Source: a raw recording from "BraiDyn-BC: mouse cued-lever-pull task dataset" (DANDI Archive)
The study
The collection links cortex-wide calcium imaging to behaviour while 25 water-restricted, head-fixed mice learn over 15 sessions to pull a lever with the right forelimb within 1 s of a tone and hold it for water. Rest and anaesthetised sensory sessions were also recorded.

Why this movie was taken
It is one excerpt of many, not chosen for its content: training day 2, male VGluT1-Cre::Ai162 mouse VG1-GC#48, awake (60 of 231 trials rewarded that session). GCaMP6s in excitatory neurons reports population calcium, not single cells, through the intact skull. Olfactory bulbs top, visual cortex bottom, left hemisphere left. Left panel: blue-excited fluorescence, fixed contrast. Right panel: blue minus violet dF/F against each pixel's 25th percentile in the clip, -3.8% (black) to +18.3% (white); some blood-flow signal remains on vessels. Nine raw frames averaged per frame, about 0.3 s apart, 0 to 59.4 s; spatial scale not recorded. Tones (0.2 s) with successful pulls: 3.9, 20.1, 40.1, 56.3 s; water: 4.1, 20.6, 40.4, 56.6 s. Missed tone: 29.6 s. Other pulls began near 0, 8.7, 12.9, 16.0, 22.7, 25.1, 31.4, 35.8, 44.3, 48.8, 49.6 and 52.1 s; licks accompany most pulls.

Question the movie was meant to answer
Does activity across the dorsal cortex change around tones, pulls, licking, water and other movement, and if so where and when?

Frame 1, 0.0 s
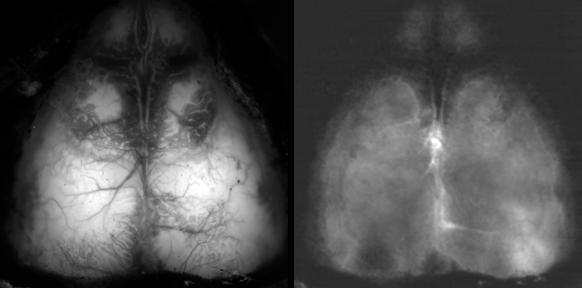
The dorsal cortex of an awake mouse lies under intact skull, from the olfactory bulbs past frontal, motor and somatosensory areas to visual cortex, with retrosplenial cortex flanking the midline. Its excitatory neurons carry GCaMP6s, which brightens as calcium enters during spiking and decays over roughly a second, so each point pools many cell bodies and processes. In other work, the left motor cortex largely drives the right forelimb through crossed corticospinal output, licking engages frontal-lateral areas on both sides, and movement and arousal raise activity widely. The experiment asks whether tones, pulls and water recruit such areas in a mouse still learning the task.

A pull begins near this moment, and most of both hemispheres already sits modestly above its own low baseline, which suggests a broadly active cortex rather than one isolated motor focus. The posterolateral right cortex, probably lateral visual or neighbouring association areas, is the most active territory, while the left posterior cortex stays near baseline. The brightest midline streak and its right-hand branch follow the sagittal sinus and a draining vein, so they probably reflect blood volume or flow rather than neurons. One frame cannot tell whether the pull caused this pattern.

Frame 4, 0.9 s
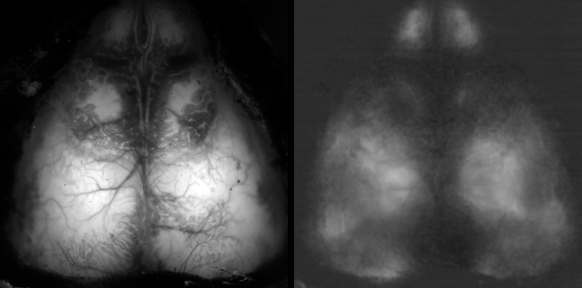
Within about 0.3 s of the pull, excitatory neurons in central sensorimotor cortex become more active on both sides, while the right posterolateral activity subsides. By 0.6 s the response has narrowed to two large patches, probably limb and trunk somatosensory cortex with adjoining motor cortex. By 0.9 s these patches are dimming but still raised, while frontal and retrosplenial cortex have fallen close to baseline. A right-forelimb command alone should favour the left hemisphere, so this near-symmetry fits sensory feedback from both sides of the body, with posture changes or licking as likely contributors. GCaMP6s decays slowly, so the lingering signal need not mean continued spiking.

The olfactory bulbs follow a different course, brightening steadily through 0.9 s as cortex declines. Mitral and tufted cells may be responding to sniffing, though no breathing record is available to test this. The midline vessel signal disappears by 0.6 s, supporting its non-neuronal reading.

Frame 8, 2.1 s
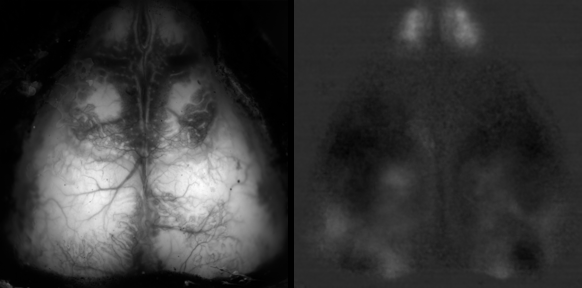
The cortical response to the pull ends, and the cortex passes into a quiet state before the next tone. Both sensorimotor patches lose more than four-fifths of their signal between 0.9 and 1.5 s. That is a half-time near 0.25 s, faster than GCaMP6s usually clears in other mice (about 0.4-0.65 s, PMC4177405), so firing probably fell sharply by about 1 s and residual blood signal may have steepened the drop. The left side keeps a compact medial focus, probably hindlimb or trunk somatosensory cortex, still faintly raised at 2.1 s after its right counterpart has become diffuse. This late left bias could reflect continuing right-sided input, but the focus seems too medial for forelimb cortex.

Visual cortex falls below baseline on both sides by 1.5 s and partly recovers, while anterolateral cortex dips later, by 2.1 s. These staggered dips may be reduced firing, though imperfectly corrected blood-volume changes could contribute. Faint medial frontal activity around 1.8 s is brief.

The olfactory bulbs stay bright throughout, supporting a drive separate from the pull response.

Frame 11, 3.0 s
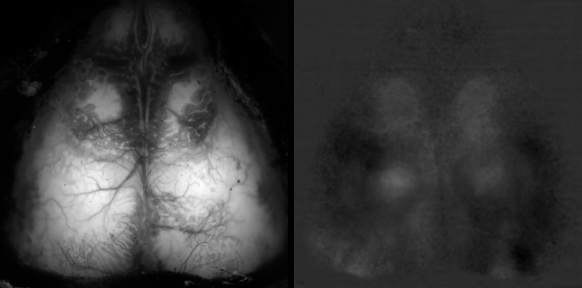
With no pull or tone recorded, the cortex generates a low-amplitude sequence of regional activity, so the "quiet state" noted earlier is not uniform silence. The left medial sensorimotor focus strengthens by 2.4 s and persists to 3.0 s, while its weaker right counterpart becomes compact again. This regrowth implies renewed spiking rather than leftover calcium from the pull, and weakens the link to right-forelimb input. Recorded body movement averages only about a third of the session mean from 2 to 4 s, so spontaneous activity is the likelier source, although a small hindlimb or trunk adjustment cannot be excluded.

Retrosplenial cortex rises on both sides, more on the left, peaks near 2.7 s and largely fades by 3.0 s as paired frontal areas, probably secondary motor cortex, become faintly active. The tone is still 0.9 s away, so calling this anticipation would be a guess. Lateral cortex stays below baseline, and the left visual dip recovers before the right.

Both olfactory bulbs drop to baseline between 2.4 and 3.0 s. Their joint decline fits a shared drive ending, perhaps a sniffing bout.

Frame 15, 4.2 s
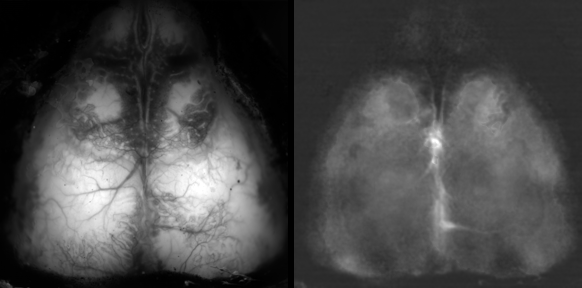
Before the tone, a posterior-medial network activates on its own. By 3.3 s left visual cortex and paired medial frontal areas rise, and by 3.6 s both visual cortices, retrosplenial cortex and secondary motor cortex are active together, while the limb/trunk sensorimotor patches stay low. This resembles the bilateral ongoing fluctuations of mouse cortex, strongest near the midline, that occur without stimuli or overt behaviour (PMC6510533), and recorded body movement is indeed low from 2 to 4 s. The signal more than halves by 3.9 s, quick for GCaMP6s, so blood signal may have contributed.

After the tone and rewarded pull, the pattern reorganises by 4.2 s: frontal and lateral cortex rise on both sides, the low sensorimotor patches fill in, and the olfactory bulbs recover from a dip. Bilateral frontal-lateral recruitment fits licking and arousal with the pull, but tone, movement and water fall too close together to separate. The sagittal sinus and its right branch brighten again within one step, as at the first pull. In other mice, the large veins draining into the sinus lose blood at the onset of locomotion, before cortex gains it (PMC11931294). Less blood absorbs less light, so a similar venous emptying probably explains the flare, which could inflate the widespread rise.

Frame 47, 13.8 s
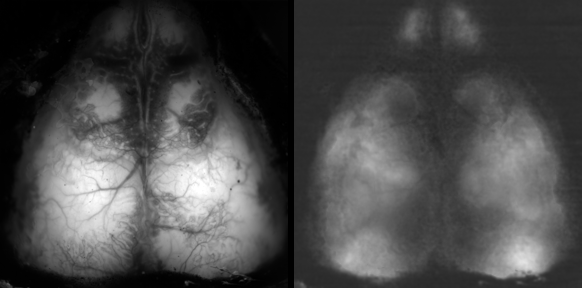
The rewarded pull drives cortex in a clear sequence, and later uncued pulls repeat a shorter version, so neither tone nor water is needed for widespread recruitment. Frontal-lateral cortex flares first on both sides, reaching about 14% dF/F at 4.5 s as pulling and licking start. Limb/trunk sensorimotor cortex builds more slowly to about 11% near 6.0 s, just after the 4.1-5.8 s pull ends. This order fits forelimb and orofacial drive followed by body feedback, while drinking continues. The olfactory bulbs peak last, at 6.3 s, and most cortex is below baseline by 8.1 s.

The 8.7 s pull recruits frontal-lateral cortex by 9.0 s and sensorimotor cortex by 9.3 s, more on the right, again not the left bias expected from right-forelimb output alone. Most of this clears by 10.8 s, while a right visual focus persists through 11.7 s.

Retrosplenial and medial frontal areas rise faintly by 12.6 s, before the 12.9 s pull, as they did before the earlier tone. This may be preparation or arousal, but two cases cannot establish it. By 13.2 s activity is broad and the sinus brightens again; by 13.8 s the vessel signal has gone while sensorimotor and visual cortex remain active.

The bulbs brighten after each pull, which weakens my earlier claim of a separate drive; movement-coupled sniffing is plausible.

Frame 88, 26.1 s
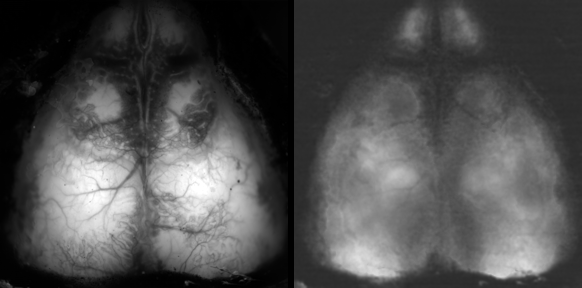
Cortex falls well below baseline by 15.0 s, then movement of different kinds recruits it in different patterns. The 16.0 s pull comes with strong body movement but no lick contact. Limb/trunk cortex reaches about 15% dF/F on both sides and visual cortex 12-17%, while frontal-lateral cortex stays near 5%, as expected if body movement rather than licking dominates. At 19.2 s the reverse appears: frontal-lateral cortex flares briefly on both sides with no pull, lick or sinus signal, perhaps from an unrecorded facial movement. The tone at 20.1 s then meets a cortex near baseline.

The rewarded pull and licking (20.6-21.9 s) drive frontal-lateral cortex first (21.0 s), while both limb/trunk patches climb to about 16% by 22.2 s, slightly more on the left. By 22.5-22.8 s a posterolateral band, probably whisker barrel cortex, joins in on both sides as another pull occurs.

By 24.6 s sensorimotor cortex is well below baseline while visual cortex, especially left, is active. Reduced firing fits, but a delayed blood-volume rise could deepen the dip. Around the 25.1 s pull, frontal-lateral cortex again rises first (25.2 s) and the left medial sensorimotor focus stands out by 26.1 s. The olfactory bulbs recover only by 26.1 s, supporting delayed, movement-coupled sniffing.

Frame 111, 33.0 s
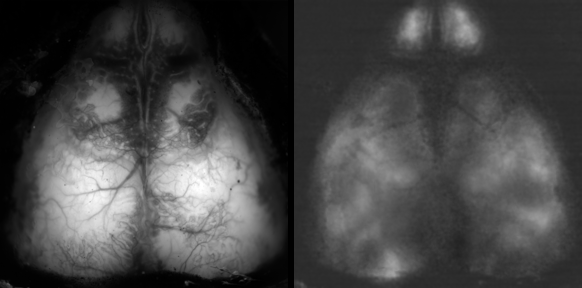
Without a pull, the tone fails to recruit the broad frontal-lateral and sensorimotor response, which a later uncued pull restores. By 29.4 s visual, retrosplenial and medial frontal cortex are strongly active while limb/trunk cortex stays low, as before the 3.9 s tone. This midline-network state therefore preceded both a rewarded and a missed tone, which weakens the idea that it signals preparation to pull.

After the missed tone at 29.6 s the network collapses, and by 30.9 s most cortex is below baseline, with visual cortex lowest. Reduced firing fits, but so rapid a fall for GCaMP6s suggests that uncorrected blood-volume changes contribute.

The 31.4 s pull reverses this: frontal-lateral cortex rises first, sensorimotor patches dominate on both sides by 32.4 s, and both fade by 33.0 s. The sinus signal returns only with the pull, supporting a movement or pressure origin. The olfactory bulbs, low through the missed trial, brighten about 1 s after the pull, again fitting movement-coupled sniffing.

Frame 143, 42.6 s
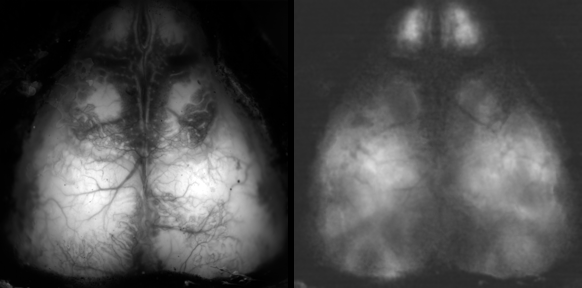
The midline network switches on and off by itself between movements, and the rewarded trial then recruits frontal-lateral areas first and limb/trunk cortex later. At 34.5-34.8 s, with no tone, pull or lick and almost no body movement, visual, retrosplenial and frontal areas activate together while limb/trunk cortex stays low. By 35.7 s visual cortex has dropped far below baseline. The collapse after the missed tone therefore need not have been caused by it. The 35.8 s pull gives only a small response, with sensorimotor cortex near 8% dF/F at 36.6 s.

Retrosplenial cortex then waxes and wanes from 38.1 s while both sensorimotor patches sit below baseline. At 40.2 s, just after the tone, visual and retrosplenial cortex rise sharply to 11-15%, in the pattern seen earlier without a tone, so a tone response cannot be claimed.

By 40.5 s paired frontal-lateral areas, probably including anterolateral motor cortex, flare to about 18% on both sides, consistent with licking and the pull. The brightest tissue has dim resting fluorescence among vessels and the sinus brightens too, so blood signal may inflate the peak. Frontal signal falls by 41.1 s while the sensorimotor patches build to about 14% at 42.0-42.3 s, as pulling and licking continue to 42.1 s. The olfactory bulbs, below baseline beforehand, climb from 40.8 s to nearly 8% at 42.0 s, again fitting delayed sniffing.

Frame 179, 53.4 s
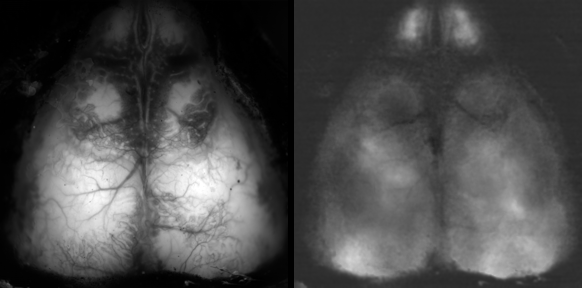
Uncued pulls drive cortex as strongly as a rewarded trial, and the last of them separates early frontal recruitment from the vessel signal. After both hemispheres fall below baseline by 44.1 s, the 44.3 s pull lasts 1.2 s with licking but earns no water. Even so, sensorimotor cortex reaches about 14.5% dF/F by 45.3 s, matching the preceding rewarded trial. Response size therefore seems to depend on sustained movement more than on reward.

After the 48.8 and 49.6 s pulls, excitatory activity spreads over both hemispheres and peaks in sensorimotor cortex near 50.1 s. Frontal-lateral cortex declines first and falls far below baseline by 51.3 s, while faint medial sensorimotor foci linger on both sides.

In the 51.9 s frame, only the end of which overlaps the pull and lick at 52.1 s, frontal-lateral areas jump to 11-12% on both sides with the sinus still quiet; it brightens only at 52.2 s. This favours a neuronal contribution, probably preparation for pulling or licking, over movement artefact alone. Sensorimotor cortex follows by 52.5 s, consistent with body feedback.

Right visual cortex dips through 52.8 s, but both visual areas are active at 53.4 s. The olfactory bulbs peak at 46.2 s, after the long pull, brighten again by 49.8 s and stay raised across the 52.1 s pull, as expected if sniffing continues.

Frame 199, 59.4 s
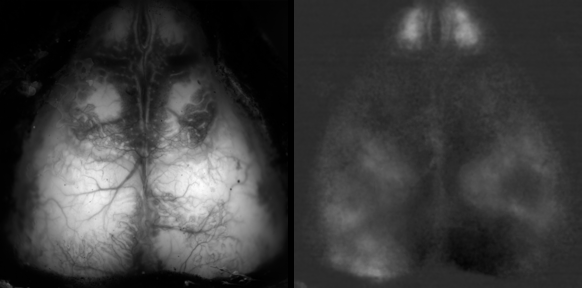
The final rewarded trial repeats the frontal-lateral to sensorimotor sequence, but from a different starting state. Paired frontal areas, probably secondary motor cortex, are active from 54.3 s and strong by 55.2 s, over a second before the tone, with no recorded pull and almost no body movement, while limb/trunk cortex is low. Tones at 3.9, 29.6 and 40.1 s met midline-network or retrosplenial activity, the one at 20.1 s met a cortex near baseline, and this one meets a frontal state, so no single pattern precedes engagement.

By 56.7 s, just after water, frontal-lateral, retrosplenial and visual cortex rise on both sides as the sinus flares. Sensorimotor cortex is high by 57.0 s and holds until about 58.2 s, stronger on the left, as pulling and licking end, and nears baseline by 59.4 s. The sinus partly re-brightens at 57.9 s, fitting repeated movement.

The olfactory bulbs, below baseline before the tone, brighten from 57.3 s and stay high as cortex falls, probably because sniffing outlasts the movement. Right posterior-medial cortex ends below baseline, from reduced firing or residual blood signal. Across the clip, widespread activity follows movement more reliably than the tone.

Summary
GCaMP6s in excitatory neurons shows the cortex alternating between movement-linked recruitment and low-movement periods with regional spontaneous activity. Limb/trunk sensorimotor cortex is active around every recorded pull, cued or uncued, but not after the missed tone at 29.6 s, and follows recorded body movement closely (r about 0.9 in 2 s bins). Frontal-lateral cortex usually peaks first on both sides and sensorimotor cortex 0.3-1.8 s later (4.5-6.0, 40.5-42.3, 57.0-58.2 s), probably as motor and orofacial drive followed by body feedback. Bouts last longest with long pulls and licking, rewarded (20.6-23.7 s) or not (44.3-46.5 s), or with strong body movement (16.0-19.0 s). The signal then falls, often below baseline, from reduced firing, residual blood signal or both. Between bouts, visual, retrosplenial and medial frontal areas activate without pulls while the body is still (3.6, 29.4, 34.8 s). The olfactory bulbs usually brighten late and can outlast cortex (59.4 s).

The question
Partly answered. Activity clearly changes around pulls and accompanying movement: widespread, bilateral, usually frontal-lateral first and sensorimotor within about 2 s. The cue and water are not required, since uncued pulls recruit the same areas and a long unrewarded pull with licking matches rewarded trials (45.3 s). The one missed tone brought no such recruitment (30.9 s), although one trial cannot exclude a small auditory response. Licking, pulling and water mostly overlap. Two events separate them a little: the 16.0 s pull without lick contact gave large sensorimotor but modest frontal activity, and at 19.2 s frontal-lateral cortex flared with neither pull nor lick. Sinus flares at movement onset, probably venous emptying (PMC11931294), may inflate early peaks, but frontal recruitment at 51.9 s came before the flare. Feedback is not the only reading of the sensorimotor signal: in other mice limb somatosensory cortex also predicts self-initiated pulls (PMC9671502). With four rewarded trials, learning effects cannot be judged.

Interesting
1. The olfactory bulbs follow sensorimotor cortex by about 0.6 s and stay high as cortex fades (42.6, 59.4 s); another mouse in this task usually shows a similar delay. Movement- or reward-linked sniffing could drive mitral and tufted cells, whose activity tracks sniffing in awake mice (PMC3610170). The delay is fairly secure, its cause is not. Record respiration and align bulb signal to sniffs, or block the nostrils.

2. Visual, retrosplenial and medial frontal cortex activate together while limb/trunk cortex stays low, at very low body movement (3.6, 29.4, 34.8 s), and visual cortex can then drop far below baseline (30.3, 35.7 s) whether or not a tone sounded. The same mouse shows a similar pattern in a rest recording without tones or rewards. This may be an internal quiet-wakefulness state competing with sensorimotor engagement. Confidence is fairly high for the pattern and low for competition. Track pupil, whiskers and eye movements, and test the anticorrelation across sessions.

3. Sensorimotor responses are nearly symmetrical despite a right-forelimb pull (left/right ratio at bout peaks about 1.1 on average, 0.75-1.34), and a left medial focus regrows with little body movement (3.0 s). Whole-body movement may dominate early in training, on top of the strong left-right coupling of somatosensory cortex seen in other mice (PMC6510533). The symmetry is fairly certain, the cause speculative. Map limb areas by sensory stimulation, add video of all limbs, and test whether left bias grows with training.

